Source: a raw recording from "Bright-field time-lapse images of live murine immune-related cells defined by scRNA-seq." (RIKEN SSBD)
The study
Single live mouse cells were filmed without labels, then isolated by an automated cell picker and profiled by single-cell RNA sequencing, which gave each cell its type. One set covers three cell lines (T cell, leukemia, hematopoietic progenitor); the other covers primary peripheral blood mononuclear cells (CD4+ T, CD8+ T and B cells).

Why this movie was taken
It is one of many recordings in a collection pairing each cell's live images with its sequencing-defined type, and was not chosen for any event. It shows one primary blood B cell; any other cell in view is of unknown type. Greyscale transmitted light, Nikon Ti2-E inverted microscope, 20x objective, one focal plane. Brightness is optical contrast and depends on focus; there is no reporter. 30 frames, 1 min apart, 0 to 29 min; no printed clock or scale bar. The field is a 32 x 32 µm crop, enlarged 4x to 400 x 400 px (0.08 µm per pixel), with fixed contrast and no averaging or dropped frames. The crop appears re-centred on the cell in each frame (inferred), so travel across the dish cannot be read. No treatment or control is recorded; medium, temperature and substrate are unknown.

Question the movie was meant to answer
No specific question is recorded; what do this cell's outline, size and internal texture look like over 29 min, and do they change?

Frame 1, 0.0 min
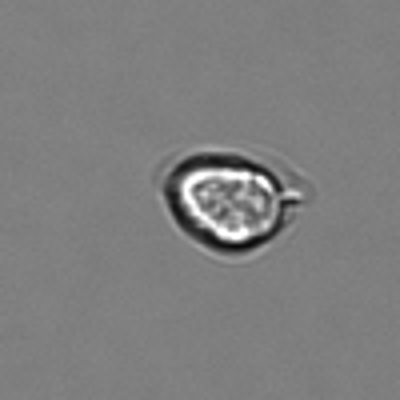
This is a single primary mouse B cell, a blood lymphocyte that recognises antigen through its surface B-cell receptor and can later become an antibody-secreting cell. Resting B cells are known to be small, with a dense nucleus filling most of the volume, a thin shell of cytoplasm and a membrane held to an actomyosin cortex by ezrin-family linkers. Cortical tension keeps such a cell round. Local actin polymerisation pushes out protrusions, while polarised contraction can shape a leading edge and a rear tail, the uropod. The recording follows how outline, size and texture behave over half an hour without labels, before sequencing gives the cell its identity.

The cell is now compact but not relaxed into a sphere: it is a clearly elongated, egg-shaped body about 9.5 by 7.5 µm, and one thin process reaches about 2 µm from its narrower end. That asymmetry suggests a polarised cortex. The process could be a uropod tip, a retraction fibre or an actin-based filopodium, and one frame cannot separate these or exclude attached debris. The sharp, continuous margin suggests an intact membrane. The mottled interior probably combines condensed chromatin with organelles in the thin cytoplasm, but bright-field contrast does not resolve a nuclear boundary.

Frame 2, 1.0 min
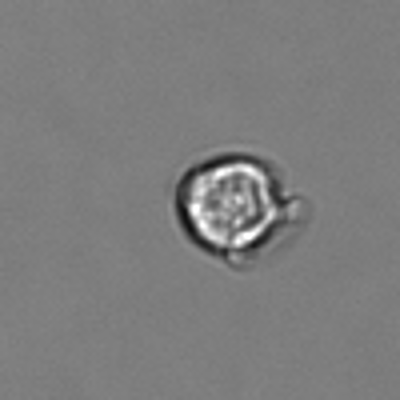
The B cell is actively remodelling its cortex: within a minute the body has shortened along its long axis and widened to a nearly round shape, about 8.5 by 8 µm, while small protrusions form at its edge. The width grows by roughly half a micrometre and the projected area barely changes, which fits actomyosin tension pulling in the elongated end and spreading its contents sideways, though a cell rolling or tilting could also look shorter. The weaker rim contrast suggests a focus change, and I see no sign of volume loss.

The thin process has become a wider, blunt-ended projection, and a second, smaller knob has appeared about a quarter of the way around the margin. Such rapid change makes inert debris less likely and weakens the simple retraction-fibre reading. The knobs could be small blebs, where pressure lifts membrane off the cortex, or actin-driven ruffles. A faint edge spans the gap between them, possibly a thin lamella, possibly a diffraction fringe. The interior texture has rearranged, but focus or rotation could explain that.

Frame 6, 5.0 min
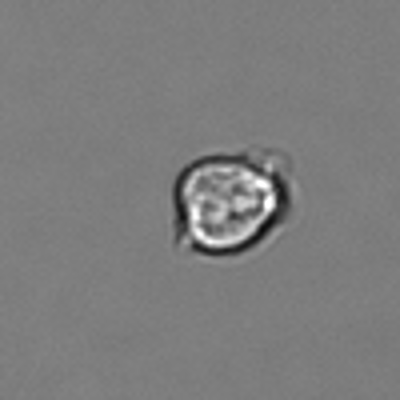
The B cell keeps remodelling its surface, and each shape gives way to another within about a minute. It rounds up with ruffling confined to one side (2 min), then distorts into a wedge with a cleft in that flank (3 min). It is nearly round again at 4 min and ends mildly egg-shaped, about 9.5 by 8 µm and less elongated than it began. The cortex is probably contracting and yielding locally, without settling on a lasting front and rear, though tumbling could contribute to the changing outline.

At 4 min a smooth dome about 2 µm wide, nearly free of granular texture, bulges from the side opposite the earlier ruffling, where a small tuft stood a minute before; at 5 min it is gone. That fits a bleb, which in other cells fills with cytosol within 10 to 30 s and is drawn back over a minute or two as a cortex rebuilds beneath it and contracts [PMC4632591]. A faint veil and a small spike now sit at opposite margins, so actin-driven protrusion probably operates too. The return to a compact outline and lack of fragmentation argue against advanced apoptosis, but cannot exclude early stress.

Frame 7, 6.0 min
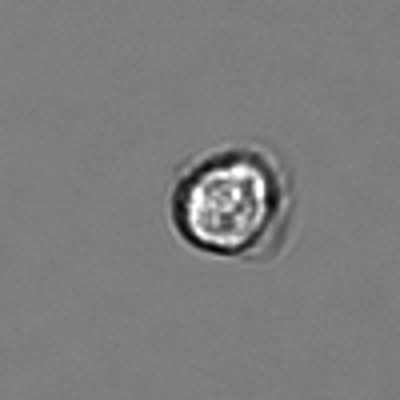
The B cell has withdrawn its small protrusions and put out a broad, shallow one on a neighbouring flank, so protrusive activity again shifts around the cortex within a minute. The spike at one margin and the compact veil opposite it are no longer visible. A faint crescent, free of granules and up to about 2 µm wide, now borders roughly a quarter of the body next to where the veil was. Its low contrast suggests a thin layer, probably an actin-driven lamella, though a shallow bleb or the old veil carried round by cell rotation would look similar. A diffraction fringe alone is less likely, because the crescent is much wider than the halo elsewhere.

The main body has rounded slightly, to about 8.5 µm each way with blunt corners, consistent with cortical tension pulling in its longer axis. The thicker dark rim and finer internal mottling suggest a change in focus or tilt, so I would not read them as cortical thickening or chromatin change.

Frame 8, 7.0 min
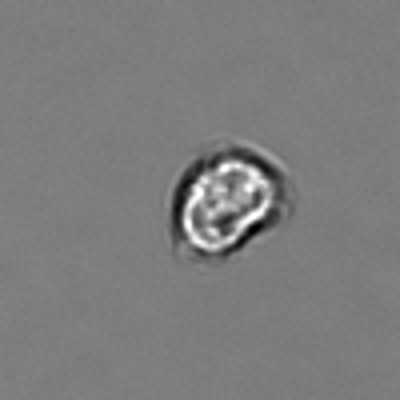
The B cell has withdrawn the broad crescent and flattened the same flank into a shallow dent, turning the nearly round body into a bean about 10 by 7.5 µm. Protrusion giving way to indentation there within a minute suggests that actomyosin contracted locally as the thin layer was pulled back. This would fit a collapsing lamella or a retracting bleb, so it does not settle which the crescent was. A rotating cell showing a different profile remains possible.

A small break in the dark rim lies roughly opposite the dent, hinting at contraction around a waist, though one focal plane cannot show a ring. Nothing here indicates division, and the cleft at 3 min also reversed. Faint material now remains only as a small knob at one end of the long axis and a thin fringe at the other, so no single leading edge is evident. The interior shows larger dark patches, perhaps from the nucleus being squeezed or turned, but refocusing could do the same.

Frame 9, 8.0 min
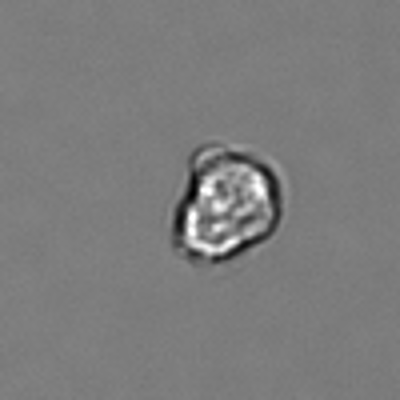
The B cell has pushed out a new rounded dome on the flank opposite the dent, while the dent itself has relaxed to a nearly straight edge. The dome is about 2 to 3 µm wide, smooth and free of granules, and a darker line separates it from the body. That fits a bleb: contraction at the dent could have raised internal pressure, lifting membrane where its hold on the cortex was weakest. The line at its base might be the old cortex, though an actin-driven ruffle or a protrusion turned into profile could look similar.

The dome sits close to the rim break seen at 7 min, so that break now looks more like a local weak point or an early bulge than a contracting waist. The flank beside the dome has become slightly concave, suggesting that contraction has shifted there. The body is again compact, about 9 by 8.5 µm, which weakens any division reading further.

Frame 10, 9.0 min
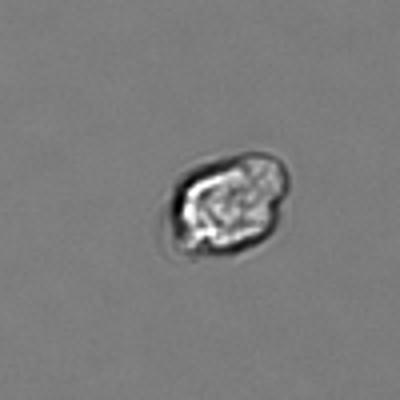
The B cell has lengthened to about 10.5 by 7.5 µm and pushed a broad lobe, about 3.5 µm wide, out of one end, while the small dome seen a minute ago is no longer visible at its former site. The lobe is larger than that dome and contains faint mottling, so cytoplasm and perhaps small organelles have probably flowed into it, driven by pressure or actin growth. It could be a new protrusion, or the old dome enlarged and carried along the margin by bleb spreading or cell rotation.

A notch marks one side of the lobe's base, where the cortex probably still resists expansion. The opposite end narrows to a blunt tip beside a small cleft, near the earlier knob, suggesting local contraction there. Lobe and tip together hint at a front and a uropod-like rear, but one frame cannot show lasting polarity. The uneven lobe and one-sided notch do not suggest division.

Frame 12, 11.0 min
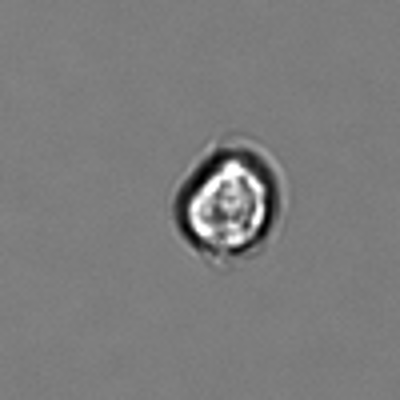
The B cell completes another protrude-and-recover cycle, drawing in the broad lobe, raising a bleb-like dome and then rounding up. At 10 min the dome, about 3 µm wide and 2 µm high, stands beside the lobe's site and almost exactly where the 8 min dome stood, so that patch of membrane may lift off its cortex more easily than others. Its smooth outline, pinched base and continuous dark line beneath fit membrane lifted off a still-contracted cortex. By 11 min it is gone and the body measures about 8.5 µm each way, consistent with actomyosin rebuilding under the membrane and pulling it back, though the dome could have turned out of focus.

A faint tuft at a break in the rim stays almost in place from 9 to 10 min while the protrusion shifts, so simple rotation in the focal plane does not explain that shift, and the lobe was probably a separate protrusion rather than the old dome carried round. By 11 min the tuft lies further round the margin, where rotation is possible. It may mark a small uropod-like rear or attachment, giving modest support for polarity. The thicker rim probably reflects rounding or defocus.

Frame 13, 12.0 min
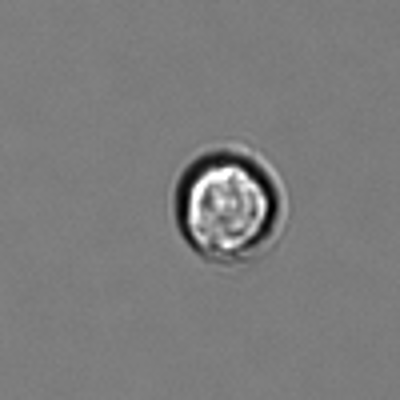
The B cell rounds up further, its calmest shape since early in the recording. The straight flank and blunt corner of a minute ago have filled out into a smooth arc, while the body stays about 8.5 µm across. Cortical tension has probably evened out around most of the margin as contraction on that flank relaxed, though a small tilt could also make the profile rounder. With the diameter nearly unchanged, I see no sign of swelling or shrinkage.

The exception is the margin that carried the tuft. The tuft has flattened into a shallow, faint cap about 3 µm wide and under 1 µm high, and the rim is still thin and broken there. The cell may be drawing in a small tail or spreading it into a low ruffle or bleb. Persistence at nearly the same site for a second frame modestly favours a local weak point or attachment, but does not establish a rear. The finer internal mottling may reflect nuclear rotation or refocusing.

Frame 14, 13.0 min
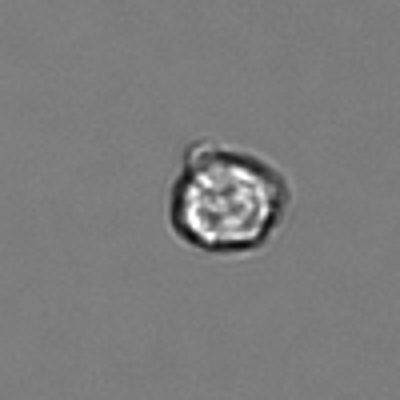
The B cell's brief calm ends: within a minute its round body becomes a blunt-cornered polygon, about 9 by 8 µm, with two new protrusions. A smooth knob, about 2 µm wide and over 1 µm high, stands out nearly opposite the old cap, with a notch at one side of its base. That fits a small bleb, with contraction along the straightened flanks probably raising pressure and lifting membrane at a weak spot. The knob rises on the same flank as the domes of 8 and 10 min, so membrane there is probably held less firmly, or the cell has turned little meanwhile. About a third of the way around the margin, a fainter, broader corner pushes out beyond a thinned, broken rim; it could be a low ruffle or a second shallow bleb.

The cap itself is gone, and a continuous, nearly straight rim has replaced it, consistent with cortex re-forming or tightening there. This weakens the idea of the cap as a lasting weak point or attachment. Two separated protrusions show no single front at this moment, but the return of blebs to one flank hints at a weak, longer-lived asymmetry. The sharper internal mottling probably reflects refocusing or tilt.

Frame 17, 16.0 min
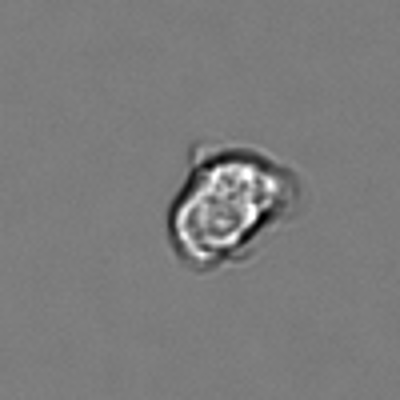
The B cell spreads a broad, very thin sheet and then pulls most of it back as its body elongates. The 13 min knob is gone by 14 min, when the body is rounder and a spike of about 2 µm projects from another flank. By 15 min a faint sheet, up to about 3 µm wide, fans out there, covering roughly a quarter to a third of the margin. Its thinness and breadth suggest an actin-driven lamella, supporting that reading of the 6 min crescent, though a shallow out-of-focus bleb remains possible.

By 16 min a straight, dark edge has replaced most of the sheet, leaving a small veil at one end of a body about 11 by 7 µm. Contraction along both long flanks probably squeezed the cell lengthwise, one flank being slightly concave; tilting could contribute. A rounded zone opposite the veil may be the nucleus. The cell looks transiently polarised, without evidence of division, and a spike near the old knob site shows that protrusion is still not confined to one end.

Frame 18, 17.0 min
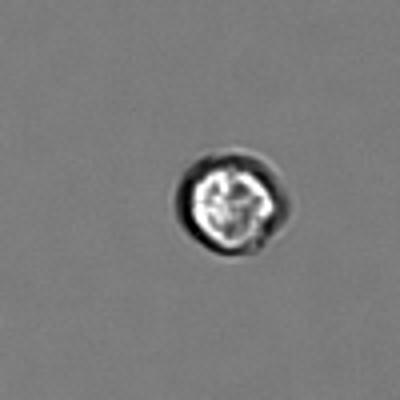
The B cell abandons its elongated shape and rounds up within a minute, from about 11 by 7 µm to roughly 8.5 µm each way. Contraction along the two flanks has probably relaxed while cortical tension pulled in the ends, though a cell tipping its long axis upright would look similar. The veil and spikes have been withdrawn or lost from focus, so the polarity at 16 min was again short-lived. The projected area is about the same, giving no sign of lasting swelling or shrinkage.

Rounding is incomplete: a low, blunt corner remains near the former veil, and the neighbouring rim is now broken and mottled where a straight, dark edge stood a minute ago. That may be a remnant of the veil or a new small ruffle or bleb over locally loosened cortex. The rounded zone suggested as nucleus can no longer be picked out, so that reading gains no support. The much thicker rim probably reflects a taller cell or refocusing, not a thicker cortex.

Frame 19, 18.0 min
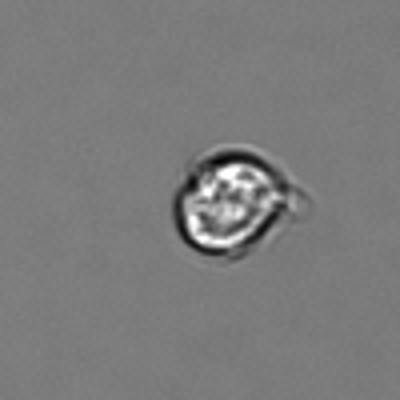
The B cell pushes a new thin protrusion out of the low corner left a minute ago, so that corner looks more like the start of an outgrowth than a remnant being withdrawn. The protrusion reaches about 2 µm and widens beyond a narrow base, where the dark rim is interrupted and the granular interior tapers toward the gap. Cytoplasm has probably pushed through a local opening in the contracted cortex, as in a necked bleb. Its faint, fan-like outline would equally suit a small actin-driven veil, or a uropod-like tail.

The neighbouring broken rim has become a nearly straight, continuous edge, consistent with cortex tightening there and helping to draw the body into a teardrop about 9 by 8 µm. A small flap remains further along that margin, and a new notch breaks the rim roughly opposite the protrusion, so remodelling is not confined to one pole. The thinner rim and altered mottling probably reflect refocusing or tilt.

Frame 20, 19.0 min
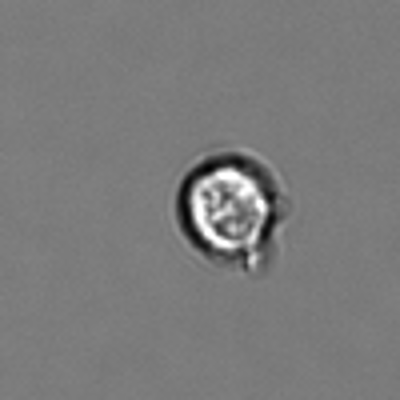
The B cell draws in most of the fan-like protrusion and rounds up to about 8.5 µm across, while the small flap further along the same margin gives way to a distinct spike. The old outgrowth has shrunk to a low knob about 1 µm high. The rim beneath it looks more continuous, consistent with cortex rebuilding at the gap and pulling the membrane back, as in bleb retraction. A withdrawing veil would look similar.

The spike projects about 2 µm through a break in the rim, beside a faint veil. It could be an actin-rich fold, a filopodium or a small uropod-like tail. Both sites keep nearly the same spacing and position, so in-plane rotation is an unlikely cause of the switch. The opposite notch has closed into a smooth arc, confining visible protrusion to one sector. That suggests weak, perhaps brief polarity. The thicker rim probably reflects rounding or refocusing.

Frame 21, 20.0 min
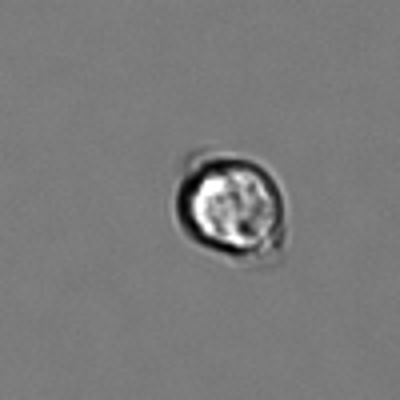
The B cell pulls its spike in to a low corner and raises a faint flap on the opposite side, so visible protrusion is no longer confined to one sector. The old fan-like outgrowth's knob has gone, leaving a smooth, continuous rim, which fits cortex closing that site. The corner lies between the knob and spike sites, with a mottled, broken rim and a thin veil. The spike may have shortened and slid along the margin, or the cell may have rolled slightly.

The new flap is about 2 µm wide, under 1 µm high and free of granules, over a slightly flattened rim. It could be a small lamella or a shallow bleb. Loosened margin has persisted in the corner's general sector since 17 min, so a weak front and rear are possible, with the corner as a uropod-like tail. The body stays about 8 to 8.5 µm across. A dark patch near the corner may be chromatin or an organelle, or just refocusing.

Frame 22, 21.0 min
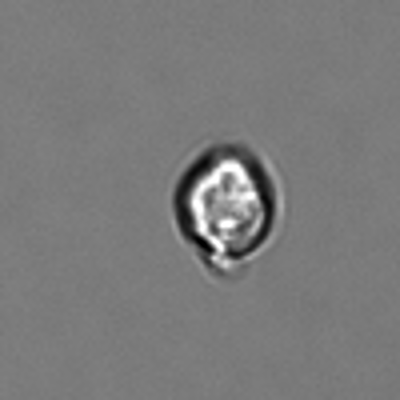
The B cell lengthens again, from about 8.5 by 8 µm to roughly 9 by 8 µm, and raises a low cap at one end while its opposite end tapers. The cap is about 3 µm wide and over 1 µm high, and a bright channel interrupts the rim at its base. Cytoplasm has probably pushed through a local cortical opening, as in a bleb, although a small ruffle or a uropod-like tail seen in profile would look similar.

The former corner now has a continuous rim and the opposite flap is no longer distinct. The cap and the tapered end lie about an eighth of the way around from those two sites, both shifted in the same direction. The cell may therefore have rotated carrying one loosened site with it, rather than closing one and opening another. That keeps a weak, persistent axis possible, but does not say which end is front. The thicker rim and rearranged interior probably reflect tilt or refocusing.

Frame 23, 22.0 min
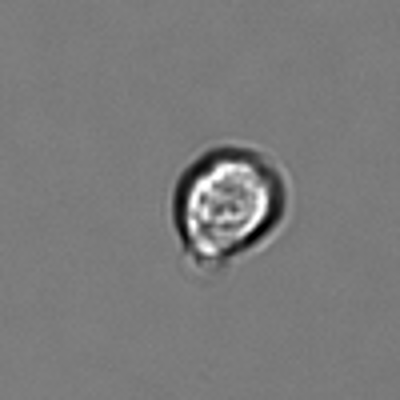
The B cell draws in most of its cap and reshapes into a teardrop about 9.5 by 8 µm, now tapering toward the cap site while the formerly tapered opposite end fills out into a broad, smooth arc. Tension along the newly straightened flank beside the gap probably narrowed this end and pushed cytoplasm toward the other. A tilt could also change which end looks narrow.

The rim remains open at the narrow end, where a faint fringe about 3 µm wide and 1 µm high replaces the denser cap. That fits a retracting bleb whose cortex has not yet closed, or a thin veil or uropod-like tail. The gap has shifted only slightly around the margin, so one loosened site probably persists, modestly strengthening a weak axis with this end as a possible rear. No leading lamella marks the broad end, so directed polarity remains unproven. The internal rearrangement could reflect rotation or refocusing.

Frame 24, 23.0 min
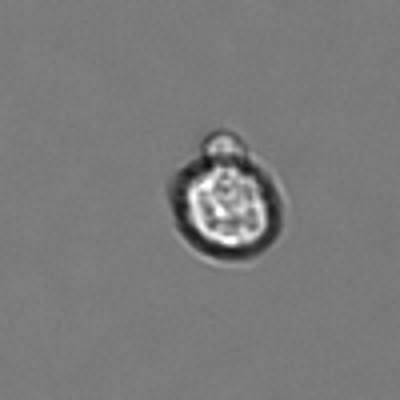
The B cell closes the open rim at its narrow end and, within the same minute, raises a large bleb-like dome almost directly opposite. A smooth, continuous arc replaces the fringe, consistent with cortex rebuilding there and restoring tension. That resealing, with contraction elsewhere, probably let internal pressure lift membrane at another weak spot. The dome is about 3.5 µm wide and 2 µm high, with its own thin outline, a pinched base and a dark band beneath it, as in the 10 min dome. The band may be cortex left behind. The granular interior tapers toward its paler centre, so cytoplasm may still be entering through a gap.

The dome points the same way as the 10 min dome and lies close to those of 8 and 13 min, so blebs have kept to one flank while the tail-like gap lay on the far side. That fits a weak axis, with pressure venting opposite a contracted end, although the narrow end itself has not lasted as a rear and a half-turn of the cell could have carried one site across. The body stays about 9 by 8.5 µm, and the dome is too small and one-sided to suggest division. A single bleb does not establish apoptosis.

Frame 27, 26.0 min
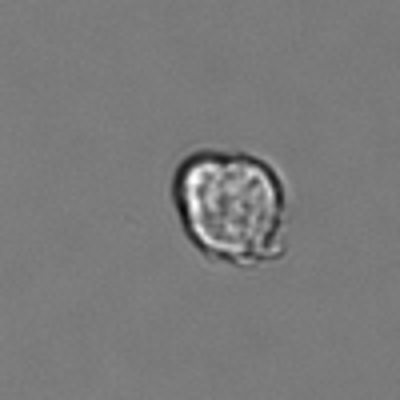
The B cell draws in the 23 min dome and then briefly extends several processes before gathering itself up again. By 24 min the dome is a low cap, its pinched base and dark band largely gone, which fits a bleb being reabsorbed as cortex rebuilds. At 25 min a rounded knob about 2.5 µm wide stands on a neighbouring flank. Nearly opposite it, a narrow finger of about 2 µm and a short spike have a faint veil between them. The knob resembles a bleb; the thin processes look more actin-based, or like retraction fibres or a uropod.

By 26 min the knob has probably merged into a broad lobe marked by a shallow notch, while finger and spike have shrunk to a folded fringe and small flap. The body remains about 9 by 8.5 µm. These folds lie near the end that resealed at 23 min, so a weak rear there regains some support, although rotation could realign the sites. The shallow notch is not evidence of division.

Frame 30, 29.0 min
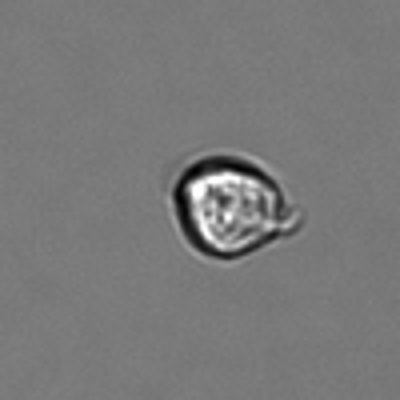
The B cell ends the recording as a teardrop with one tail, after a bleb-like knob opposite that site comes and goes. At 27 min a rounded knob about 2 µm wide stands on one flank of a pear-shaped body, facing a small tuft. The whole cell is then far fainter, but its contrast returns over the next two minutes, which points to a pass through focus rather than cytoplasm leaking from a failing membrane. By 28 min only a faint fringe remains near the knob's site, which fits bleb retraction, while the tuft's margin is broken, with a thin veil and spike. By 29 min most of the rim is smooth. Straightened flanks converge on a hooked process about 2 µm long, and the interior tapers into its base.

Tension along those flanks has probably gathered the loosened margin into a uropod-like tail, although a retraction fibre or necked bleb would look similar. The processes have kept to roughly this sector since 25 min, strengthening the weak-rear reading, but no lamella marks a front. Across 29 min the outline keeps remodelling while the body stays near 8.5 to 9 µm, without sustained swelling, division or fragmentation. Texture changes remain inseparable from focus and rotation.

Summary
This mouse B cell holds its shape through a balance between a contractile actomyosin cortex, the membrane's hold on it, internal pressure and actin-driven protrusion. That framework comes from other work; no molecule is labelled here. The cell starts elongated with one thin process (0 min), then remodels its outline almost every minute. Smooth domes consistent with blebs rise and are gone or reduced within a minute or two (4, 8, 10, 23 and 27 min), probably as cortex rebuilds beneath them; blebs in other cells retract over 1 to 2 min [PMC4632591]. Thin sheets, probably lamellae, appear at 6 and 15 min. The body rounds up at 12 min, stretches to about 10.5 by 7 µm at 16 min and is nearly round again at 17 min. A loosened margin recurs from 17 to 22 min in a sector that drifts by up to a third of the way around the cell. Processes return to much of that side from 25 min, until the cell ends as a teardrop with a hooked, uropod-like tail (29 min). No division or fragmentation is seen.

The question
The movie answers this partly. For outline the answer is clear: it changes repeatedly and reversibly, from egg-shaped with a process (0 min) to domed (8 min), elongated (16 min), nearly round (17 min) and teardrop (29 min). For size, the projected body stays at about 8.3 to 9.2 µm equivalent diameter, without sustained growth or shrinkage. Volume cannot be measured from one focal plane. For texture, the interior is mottled throughout, and after one minute its central pattern is hardly more alike than between distant frames, even allowing for rotation in the plane. Focus and tilt change too, most plainly at 27 min, so chromatin or organelle movement is not shown. The nucleus is never securely resolved; 16 min gives only a candidate.

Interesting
First, bleb-like domes and thin sheets or spikes occur in the same cell (8 and 23 min against 6 and 15 min). It may switch between pressure-driven and actin-driven protrusion; T cells with less Arp2/3 lose lamellipodia and bleb instead [PMC7028084]. I am moderately confident that there are two forms, less so of the mechanisms. Imaging F-actin and membrane together, with myosin II or Arp2/3 inhibition, would test this.

Second, the bleb-like domes and knobs at 4, 8, 10, 13, 23, 25 and 27 min all rise within about a quarter of the margin, while most thin processes, including the tails at 0 and 29 min, lie toward the opposite side. Exceptions occur (5, 16 and 20 min). Beneath the changing outline the cell may keep a weak axis, with contraction at a rear, as in polarised leukocytes [PMC7073024], driving blebs at the far pole. Confidence is moderate for the pattern, which rests on shapes sorted by eye in one cell, and low for the cause. Labelled myosin, ezrin-family proteins and a uropod marker such as CD44, in faster three-dimensional imaging with dish travel retained, would test it.

Third, this cell is larger and busier than three other B cells filmed the same way, which measure about 7 to 7.5 µm and stay mostly round; one of them raises a dome and a short spike only briefly. Activation, stress, a different B-cell subset or chance could explain that. Confidence in the difference is moderate, in any cause low. Comparing activation and stress genes in each cell's own sequencing, over many cells and with a viability dye, would separate these.

